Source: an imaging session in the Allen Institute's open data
# Within ten minutes, most inhibitory cells in one mouse's visual cortex turn from the pictures to the gaps between them

For the first three minutes of this session, a flashed photograph excited two thirds of the inhibitory neurons recorded in a mouse's primary visual cortex and suppressed almost none. Within ten minutes that shared response had largely gone. The biggest group of cells now climbed while the screen was blank, and each new flash cut the climb short. A minority, about one cell in nine, kept answering the pictures strongly for the whole hour.

The mouse, meanwhile, was apparently not doing its task. It could earn water by licking when the picture changed, but it answered none of 352 changes, and only one lick was registered all session. It spent the hour sprinting and stopping. The recording therefore shows how cortical inhibition responds to repetition and movement when no reward is being earned. It also caught something unexpected at the very end: a film cut the signal of layer 1's inhibitory cells by two fifths.

## The circuit and the experiment

Cortical inhibitory neurons come in several families. Parvalbumin cells inhibit the cell bodies of excitatory neurons. Somatostatin cells inhibit their dendrites, and other inhibitory cells too. VIP cells, named for a peptide they make, trade inhibition with somatostatin cells. Layer 1, just under the brain's surface, has its own inhibitory cells, which act on the topmost dendrites of neurons below.

In this five-month-old female mouse, inhibitory neurons of all families carried the calcium indicator jGCaMP8s, so any assignment of a cell to a family is a guess. The Allen Institute imaged eight planes, from 40 µm (taken as layer 1) to 330 µm deep, about 11 times a second. They held 472 distinct cell bodies. Response sizes below are changes in fluorescence as a percentage of a cell's own average. Unless stated otherwise, the estimated glow of surrounding axons and dendrites, called neuropil, has been subtracted.

After five minutes of grey screen, the mouse saw one of eight photographs for 250 ms every 750 ms, for an hour. Each picture repeated several times before another replaced it, and 194 flashes were left out. Five more minutes of grey followed, then ten showings of a 30-second film. The photographs were the protocol's second set, which the mouse had probably met on an earlier day.

Five free drops of water in the first minute drew no registered licks either, so a faulty or misplaced lick sensor cannot be excluded. There is only a hint that the mouse noticed changes: when running fast, it slowed about 3 cm/s more after a change than after a repeat.

## Two thirds of the cells rise when a picture is missing

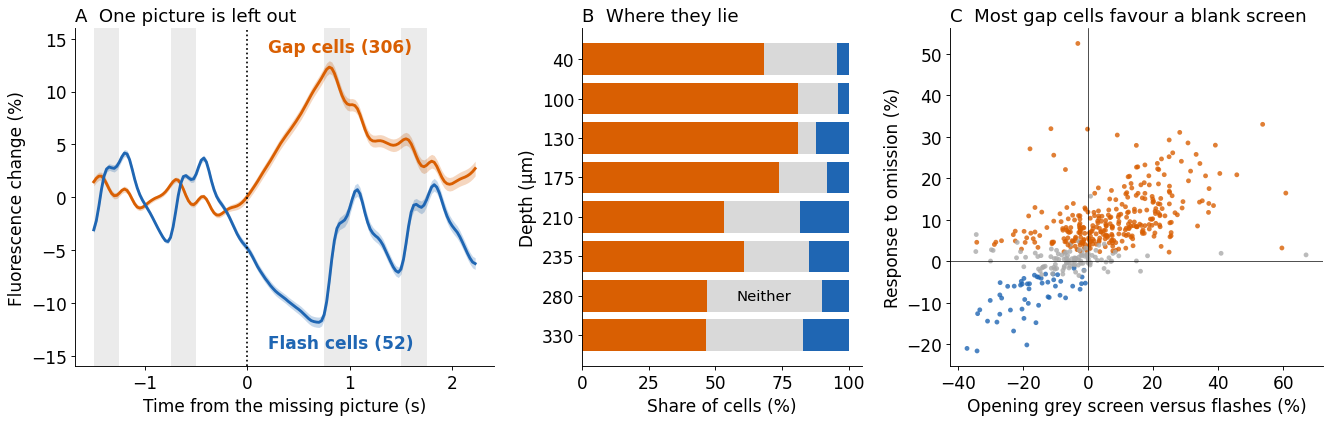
When a flash was left out (panel A, where grey bars mark pictures), 306 cells, or 65%, rose significantly, by 11% on average. Call them gap cells. Another 52, or 11%, fell by 8%, presumably because they missed their usual drive. Call them flash cells. Their fall is clear only once the brightening neuropil is subtracted. The groups lie on a continuum, but randomly chosen ordinary flashes put at most two cells in either, and the pattern across cells was the same on odd and even omissions (correlation 0.96). Gap cells made up 77% of the cells at 40–175 µm and 47% of those at 280–330 µm (panel B).

The rise looks more like release from suppression than like surprise. It began about 250 ms before the missing picture was due, continued smoothly through that moment, and stopped when the next picture arrived. It did not need movement: it reached 14% in the still mouse and 8% during running. Most tellingly, a cell's omission response went with its activity on the opening grey screen, before that day's rhythm of flashes had begun (panel C, rank correlation 0.66). On that screen, 70% of gap cells were brighter than during the first ten minutes of flashes, and all 52 flash cells were dimmer. On the closing grey screen, 83% of gap cells brightened.

Ramps during omissions are known in VIP cells (Garrett and colleagues, eLife, 2020). Electrical recordings suggest that in visual cortex they continue an after-effect of the last picture, and that they are not confined to VIP cells (Nitzan and Buzsáki, Science Advances, 2025). Here they involved so many cells, including 32 of the 47 in layer 1, that several families probably take part. The likely mechanism is that each picture recruits inhibition or withdraws excitation, and the cells recover during the following second.

## The response to pictures reverses over the first minutes

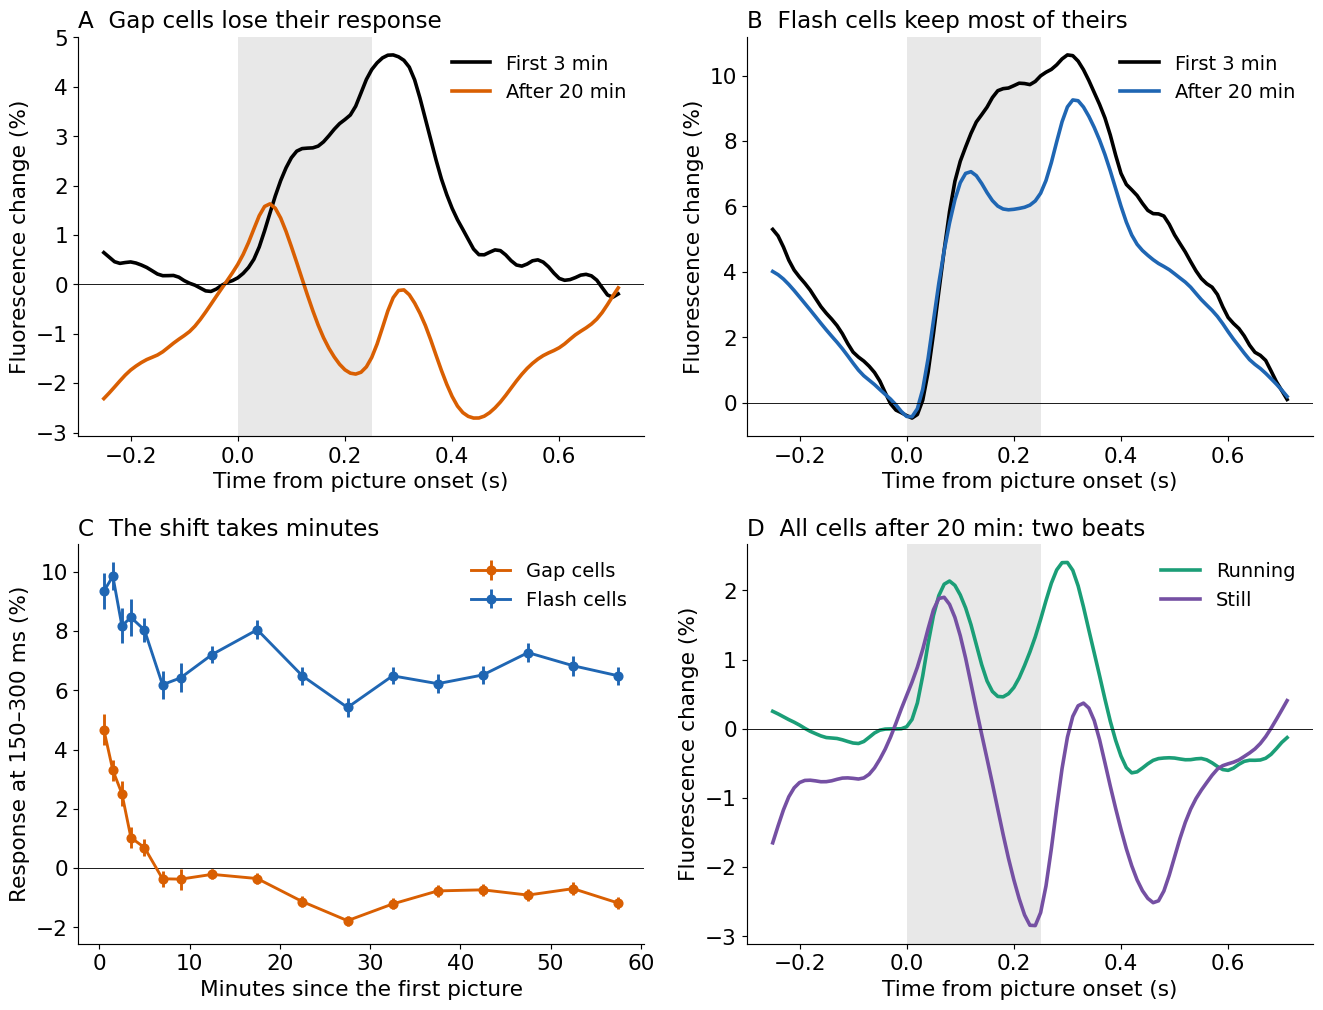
Gap cells did not begin the hour suppressed by pictures. In the first three minutes, a repeated picture raised their fluorescence by 3.5%, measured 150–300 ms after its onset. After minute 20, the same pictures lowered it by 1.1% (panel A). The response decayed with a time constant of about four minutes and crossed zero at around seven (panel C). The sign reversed for all eight pictures. A climb ahead of each flash also emerged: invisible at first, it later amounted to 2.8% over the last 250 ms of grey. The late suppression is a fall from this climb.

The shift reached nearly the whole population, with 448 of 472 cells responding less than at the start. Early on, pictures significantly excited 325 cells and suppressed 5. In later stretches with the same number of flashes, they typically excited 65 and suppressed 91. Over the full late period, 118 cells had gone from significant excitation to significant suppression, and none had gone the other way.

Flash cells were comparatively spared (panel B), partly by definition, since only a cell that still answers pictures can miss one. Their sustained response fell from 9.2% to 6.5%, while their initial rise, at 50–100 ms, changed little (4.1% to 3.8%). The fast visual input thus appears to keep arriving, and what fades is the activity that follows it. This also argues against a fading dye, and the focal planes drifted by no more than 1.5 µm.

Running explains only a little of the shift. Counting only flashes seen while running, gap cells still went from +4.3% to −0.5%, although the late suppression was much deeper in stillness (−2.3%). The neuropil lost its response too, and it colours these numbers. With none subtracted, gap cells went from +4.1% to −0.2%. Those that stood out most brightly from the neuropil went from +1.6% to −1.7%. The downward shift is therefore firmer than the size of either the early excitation or the late suppression.

Garrett and colleagues found that VIP cells are driven by novel pictures but suppressed by familiar ones, comparing separate sessions. Here a similar transition took minutes and spread across much of the inhibitory population. One guess is that pictures regain some novelty overnight and lose it again quickly. Another is ordinary adaptation to flashing. A third is that the start of the task, with its free water, aroused the mouse in a way that running speed does not reveal. Pupil size was not available to test this.

Two observations limit the analogy with novelty. A change of picture late in the hour did not bring the early response back: gap cells gave −0.8%, against +7.3% for early changes. And the omission ramp was already present in the first five minutes, though smaller. Leaving out moments when the mouse sped up, it averaged 5% over six early omissions, against 11% after minute 20.

## The adapted circuit answers each flash with two beats

As the sustained response faded, the population's single hump split in two (panel D above). Activity peaked about 80 ms after picture onset, dipped, and peaked again at about 300 ms. The dip, measured against the two peaks, was absent in the first three minutes. After minute 20 it was about 2% deep during running and 4% during stillness. Running also shifted its timing. The trough came at about 180 ms in the running mouse and 240 ms in the still mouse, and the second peak at about 300 and 330 ms.

The spacing of the peaks corresponds to 4–5 cycles per second. Familiar stimuli are known to evoke oscillations near 5 Hz in mouse visual cortex (Gao, Lim and Chubykin, Journal of Neuroscience, 2021), and the two beats may be a short burst of that rhythm. The rival explanation is a response to the picture's disappearance at 250 ms, which would give similar spacing. During running, however, the second rise began while the picture was still on, which suggests a rebound from inhibition. In the still mouse the timing fits either account, and both may contribute.

## Sprints begin with a shared burst, then divide the cells by depth

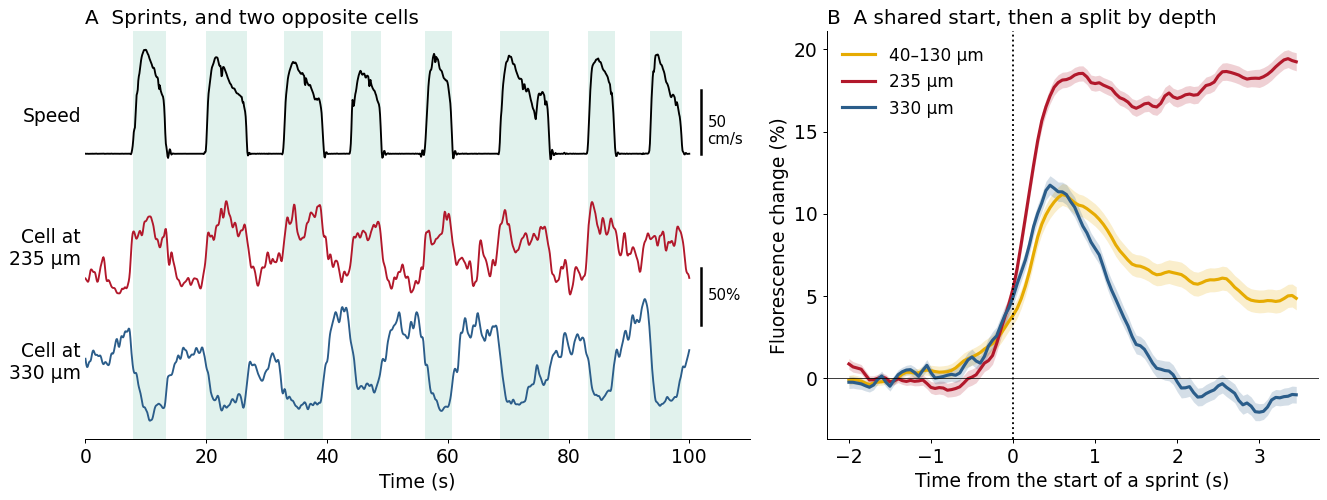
The mouse ran for 51% of the hour, at a median 45 cm/s, and covered about 780 m. Typical sprints lasted 4.5 seconds and typical pauses 4.8 (panel A).

Across 152 clean starts from rest, 401 cells (85%) were significantly excited in the first second. Of all 472 cells, 177 were already rising 100–400 ms before the wheel turned. The population peaked at 13% after 0.6 seconds, more than a second before the mouse reached top speed. That is about twice the peak that a picture evoked in the opening minutes.

About two seconds into a sprint, the cells had parted ways (panel B, which includes the two extreme planes). At 235 µm, 55 of 61 remained excited and only one was suppressed; most at 280 µm also stayed excited. At 330 µm, 25 of 58 were excited and 27 suppressed, so the average returned to rest. Layer 1 was also mixed, with 17 of 47 suppressed. Without neuropil subtraction only about six of the deepest cells were suppressed, and each depth is a single field of view, so this layering needs confirmation.

Movement of the brain is unlikely to be the main cause. A vertical shift should brighten a cell in one plane while dimming it in the next. Yet of 19 cells matched across neighbouring planes by position and resting activity, 16 changed in the same direction in both. This check does not cover the deepest plane.

Running more than doubled the flash cells' late response to pictures, from 3.6% to 8.4%. Overall, a cell's link to running did not predict its omission response (rank correlation −0.04). But the two went weakly together at 100–175 µm (+0.21) and were opposed in layer 1 (−0.42). A VIP-like group may carry both signals, but is unlikely to be their only carrier. The breadth of the running effect agrees with the finding that locomotion excites VIP, somatostatin and parvalbumin cells alike during visual stimulation (Pakan and colleagues, eLife, 2016). A plausible mechanism is a widespread arousal or motor signal at each start, followed by local inhibition that pushes some cells back down.

## A film quiets layer 1

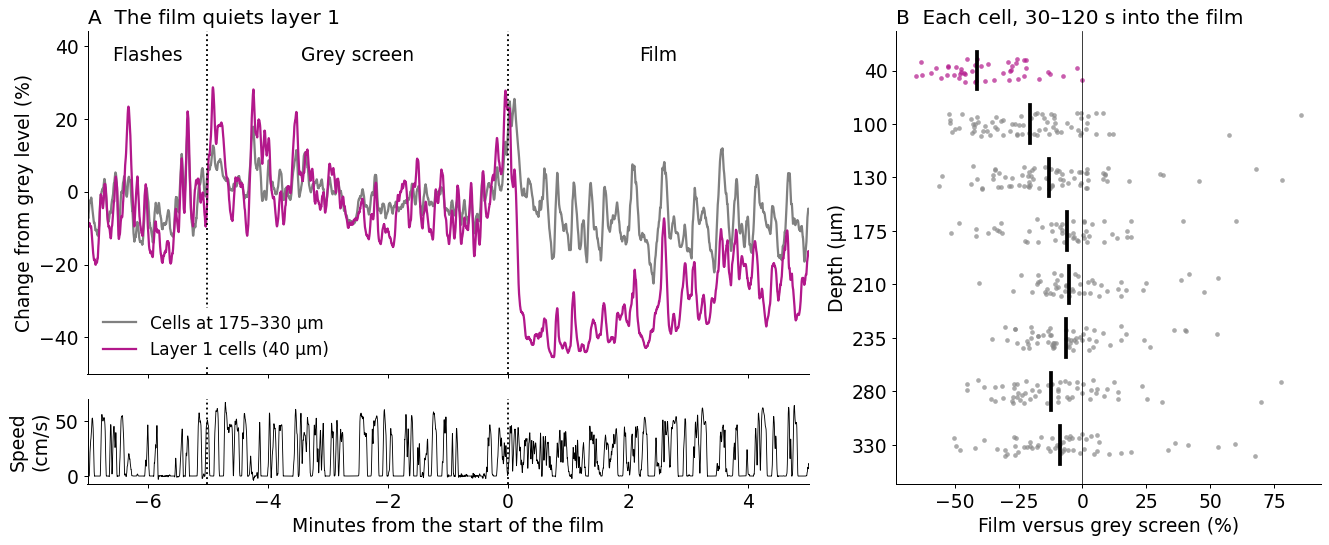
One of the largest shifts of the session came with the film. Layer 1 cells, briefly very active just before it began, fell steeply over its first 10–15 seconds (panel A). Between 30 and 120 seconds into the film, virtually all 47 were dimmer than on the preceding grey screen, by a median of 41%. Against their level during the flashes, the fall was 29%. No earlier 90-second stretch came close to this low.

The effect weakened quickly with depth (panel B, where black bars are medians). It was 21% at 100 µm, 13% at 130 µm and 8% among deeper cells. Flash cells went the other way and brightened by about 15%, back to their level during the flashes. Being a gap cell was not enough to produce the fall: gap cells lost 46% in layer 1 but only 11% at 175–235 µm. Layer 1 then crept back as the film repeated, regaining about 40% of the lost signal by the final three showings.

The fall belonged to the cells themselves: with nothing subtracted, their bodies dimmed by 20% and the neuropil around them by only 7%. Mean running speed was 17 cm/s both before and during it, and the fall was the same size in running and still moments. The mouse did run more choppily and pause less, however, so a change of internal state may have contributed. The film also began only once.

In auditory cortex, somatostatin cells strongly inhibit a major class of layer 1 cell, and suppress it more as sounds get louder (Abs and colleagues, Neuron, 2018). A continuous moving scene could engage the same circuit here. If so, and this is a guess, the film hands control of the uppermost dendrites from layer 1 cells to somatostatin cells, and repetition gradually hands it back.

## A few dozen cells tell which picture is on

Inhibitory cells were not indifferent to content: 385 of 472 distinguished among the pictures, though most did so weakly. On held-out stretches of the session, a linear readout named the picture on 34% of flashes from 10 random cells, 65% from 40, 90% from 160 and 95% from all of them. Chance was 12.5%. These scores draw on signal left over from earlier repeats. From the fresh rise to a single flash, 40 cells scored 33% and all cells 77%.

Forty flash cells reached 88% from their overall fluorescence, whereas forty gap cells reached 57%. Flash cells probably inherit their preferences from the excitatory neurons that drive them. Running raised the accuracy of 40 random cells from 57% to 75%. The great fading of the first minutes cost nothing, with accuracy at 64% early and 66% late. What faded was probably a signal common to all the pictures.

Behaviour was easier to read than content. With chance at 50%, ten random cells told running from stillness 92% of the time, and one picture from another 72%. Forty detected an omission with 91% accuracy. Picture changes, the events the task rewards, were the hardest, at about 83% from all 472 cells. A change evoked 1.8% on average against 1.0% for a repeat, and 86 cells significantly preferred changes. This quick adaptation was complete by the third showing of a picture.

The previous picture also lingered. On the first flash after a change, overall fluorescence levels pointed to the old picture at least as often as the new one (52% against 46%), although the fresh rise in fluorescence named the new one 89% of the time. The slow decay of calcium signals could produce this, so it is not evidence of memory.

## Three unusual cells

One cell at 330 µm was almost a mirror image of the running wheel (the lowest trace in the sprint figure). Its correlation with speed was −0.73, and it dimmed by a third during running while its neuropil brightened by 3%. It behaved the same way on both grey screens, so it reported stillness with or without pictures. Inhibition from neighbours excited by running is the obvious candidate cause.

One layer 1 cell rose by 52% on omissions, five times the gap-cell average. It was no brighter over most of the opening grey screen than during the flashes, but 14% brighter on the closing one, and its climb began before the missing picture was due. Even this cell seems to be recovering from the last picture rather than signalling a broken sequence.

One flash cell at 130 µm was strikingly choosy. Picture identity explained 74% of the variation in its activity from one run of repeats to the next, against 19% for the median flash cell and 9% for the median gap cell. It may draw on a small set of similarly tuned excitatory partners.

## What this session suggests

In this one mouse, inhibition in visual cortex had several separable parts. A small group of cells followed the pictures throughout and carried the clearest information about them. A much larger, mostly superficial group joined in for a few minutes and afterwards climbed between pictures. Movement cut across both groups, and layer 1 fell far more than deeper cells during the film. None of this needed successful task performance. Whether the early reversal reflects fading novelty, adaptation or fading arousal remains open, but an average over the whole hour would have hidden it.

